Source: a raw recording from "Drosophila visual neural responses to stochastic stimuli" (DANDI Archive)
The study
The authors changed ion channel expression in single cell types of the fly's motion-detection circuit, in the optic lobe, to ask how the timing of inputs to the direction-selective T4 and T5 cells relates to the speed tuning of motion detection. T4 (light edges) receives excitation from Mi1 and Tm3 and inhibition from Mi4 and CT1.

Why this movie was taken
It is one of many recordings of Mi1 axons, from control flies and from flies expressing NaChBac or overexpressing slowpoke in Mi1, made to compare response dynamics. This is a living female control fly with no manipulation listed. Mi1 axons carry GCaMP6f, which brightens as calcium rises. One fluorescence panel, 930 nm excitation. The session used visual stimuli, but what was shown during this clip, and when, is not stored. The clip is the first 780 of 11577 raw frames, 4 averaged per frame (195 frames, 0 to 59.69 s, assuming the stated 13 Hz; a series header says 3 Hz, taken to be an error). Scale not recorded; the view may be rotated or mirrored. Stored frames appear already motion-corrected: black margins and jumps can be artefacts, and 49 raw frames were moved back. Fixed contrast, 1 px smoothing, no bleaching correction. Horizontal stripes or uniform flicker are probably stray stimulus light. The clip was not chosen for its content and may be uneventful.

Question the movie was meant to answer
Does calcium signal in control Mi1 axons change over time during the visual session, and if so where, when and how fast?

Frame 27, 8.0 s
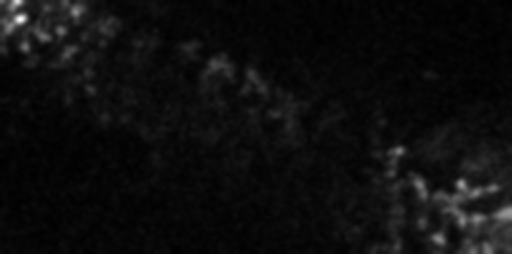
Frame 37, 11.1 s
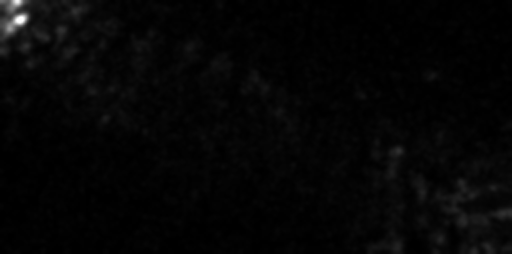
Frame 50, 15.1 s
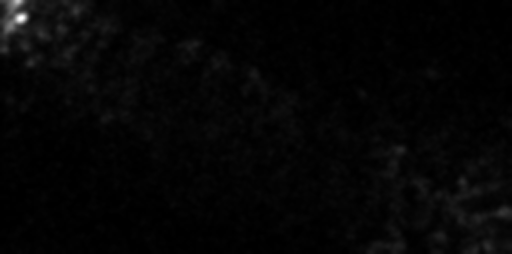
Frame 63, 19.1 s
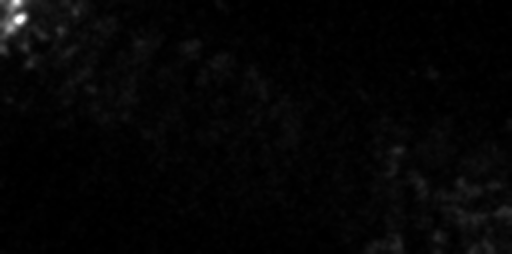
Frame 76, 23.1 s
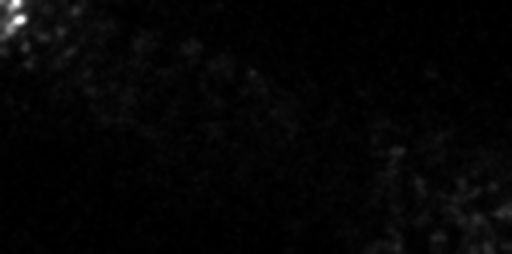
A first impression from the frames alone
One group of Mi1 terminals runs in antiphase: it lights in the dark after each flash and falls once light returns. Seen: the outermost far terminals brighten about 0.3 to 0.7 s after each stray-light offset (for example 6.8, 11.1, 15.1, 19.1, 23.1, 27.1 and 31.1 s), while nearly all other columns are at baseline. They fade soon after the next light onset. Known: Mi1 is an ON cell driven by light increments, so an apparent OFF response is unexpected. Inference: these columns may view a screen region of opposite contrast, or may show post-inhibitory rebound after surround suppression by the wide flash. The delay and the column specificity make rebound worth testing. Stray light and gain cannot produce opposite signs in neighbouring columns.

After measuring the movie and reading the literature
Edge terminals of Mi1 brighten after light-off
In one normal fly, three bright spots of nerve endings at one edge of the picture brightened after all seven light flashes ended and gained nothing when the flashes began, most likely because of where in the scene they look, although that cause was not tested.

What cannot be tested comes first. The stimulus is not stored, receptive fields were not mapped, and the source paper could not be opened. So the cause is inference.

What is seen: Mi1 neurons are ON cells, and their terminals should brighten with light. Seven flashes of about 2 s, every 4 s, can be timed from stray light. All 24 measured spots beyond 110 px along the band rise at 6 or 7 of 7 onsets and none is raised after 6 or more offsets. The 3 spots at the outermost tip do the opposite: raised after 7 of 7 offsets, no rise at any of 7 onsets. The 12 spots between rise at every onset, and 5 of them also show a weaker dark-phase rise, which scattered light might explain. The tip average climbs to 57-93 after offsets, against 14 in the dark before the first flash. Saturation, drift and background do not explain it, and averaging four frames blurs timing by about 0.3 s without reversing sign.

The label 'antiphase group' is too strong. At 0.3 s the tip brightened together with all other columns, like normal ON cells, unless that was the start of scanning. After the last flash it stayed high for about 4 s, long for a rebound, although another stimulus may have started.

The favoured reading is that these are ordinary Mi1 terminals looking at or beyond the edge of the flashed area, or at a part of the scene with another light history. The sharp border and the position at the end of the band fit. Moving sweeps drive the tip weakly, but they also drive weakly the neighbours that do respond to flashes, and black margins hide part of the sweeps; this test is inconclusive. Geometry alone does not explain a peak six times the dark level, so local light or release from surround inhibition must add something.

One other control includes one flash offset. There 5 of 20 column bins recover after the flash while others fall, but only to their usual level and in the middle of the image. Weak sweep drive goes with inversion there (rho -0.51), with clear exceptions. The strong form therefore rests on one fly and perhaps one to three columns. Four other movies contain no such flashes.

In print, Mi1 terminals return to baseline at offset (PMC13211874). The nearest paper, PMC6845231, kept only Mi1 regions positively correlated with flashes, so deviant regions were anticipated. What is left as new is their clustering at one end, with a sharp border, in one fly. The observation is confirmed; the rebound idea is possible but undemonstrated. The stimulus file and a receptive-field map would settle it.

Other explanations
1) Rebound or sustained release from surround inhibition within Mi1, as the main cause (about 0.2). FOR: slow rise, size above dark level, growth over the first four cycles (57 to 93). AGAINST: the tip dips only from 14 to 9 in the first flash; about 4 s of high signal after the last offset is long for a transient rebound, though later stimuli may have begun by then. Deciding test not possible here: local spots versus wide flashes with mapped receptive fields, or receptor block. 2) Another cell type labelled by the driver (about 0.1). FOR: very bright, no ON rise in 0/7. AGAINST: shared response at 0.3 s. Needs a structural marker; not available. 3) Motion, stray light, saturation, display or decoding (about 0.03). AGAINST: opposite signs in one frame, 7/7 cycles, unsaturated pixels, sub-pixel shifts. 4) Light scattered from the tip may explain the weaker dark-phase rise in the 5 intermediate spots (not excluded), not the tip itself.

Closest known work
Nearest: PMC6845231 (opened): Mi1 GCaMP6f with 5 s full-field flashes gives an ON peak and plateau; only Mi1/Tm3 regions positively correlated with the stimulus were kept, citing Fisher et al. 2015a. Same: cell, indicator, flash, sorting by sign. Differs: no traces or map of the discarded regions in the passages read. Left as new: only that, in this fly, such terminals cluster at one end of the band with a sharp border and an OFF peak above dark level. PMC13211874 (opened): Mi1 terminals return to baseline at light offset; C2 feedback suppresses Mi1; Mi1 has a fast ON and slow OFF subfield. No opposite-sign group in the passages read. PMC8371135 (opened): CT1 responds to ON bars around its OFF centre; same kind of opposite-sign surround, other cell. PMC7485980 (opened): nothing relevant found. Freifeld et al. 2013 (lateral interactions) is a lead seen only in citations; not opened.

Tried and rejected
Motion of the tip into view: rejected by registration. Saturation: rejected with unsaturated pixels. Stray-light step: rejected by subtracting two background corners. Travelling wave along the band: rejected, zones with sharp borders instead. Sweep test of the tip's receptive field: inconclusive, since margins hide part and the ON-responding neighbours are also weakly driven. Sweep drive versus inversion in the second fly: moderate correlation, imperfect match. 4 s periodicity in the other four movies: absent, so they neither support nor contradict. Projection, averaging and excerpting: four raw frames averaged give 0.31 s bins, which blur latency by about one bin but cannot reverse sign over 2 s phases; the images are single-plane, with no projection stated; raw motion correction was not ours, but unmoved frames show the effect; the excerpt holds all seven flashes seen, with the following stimulus unknown.

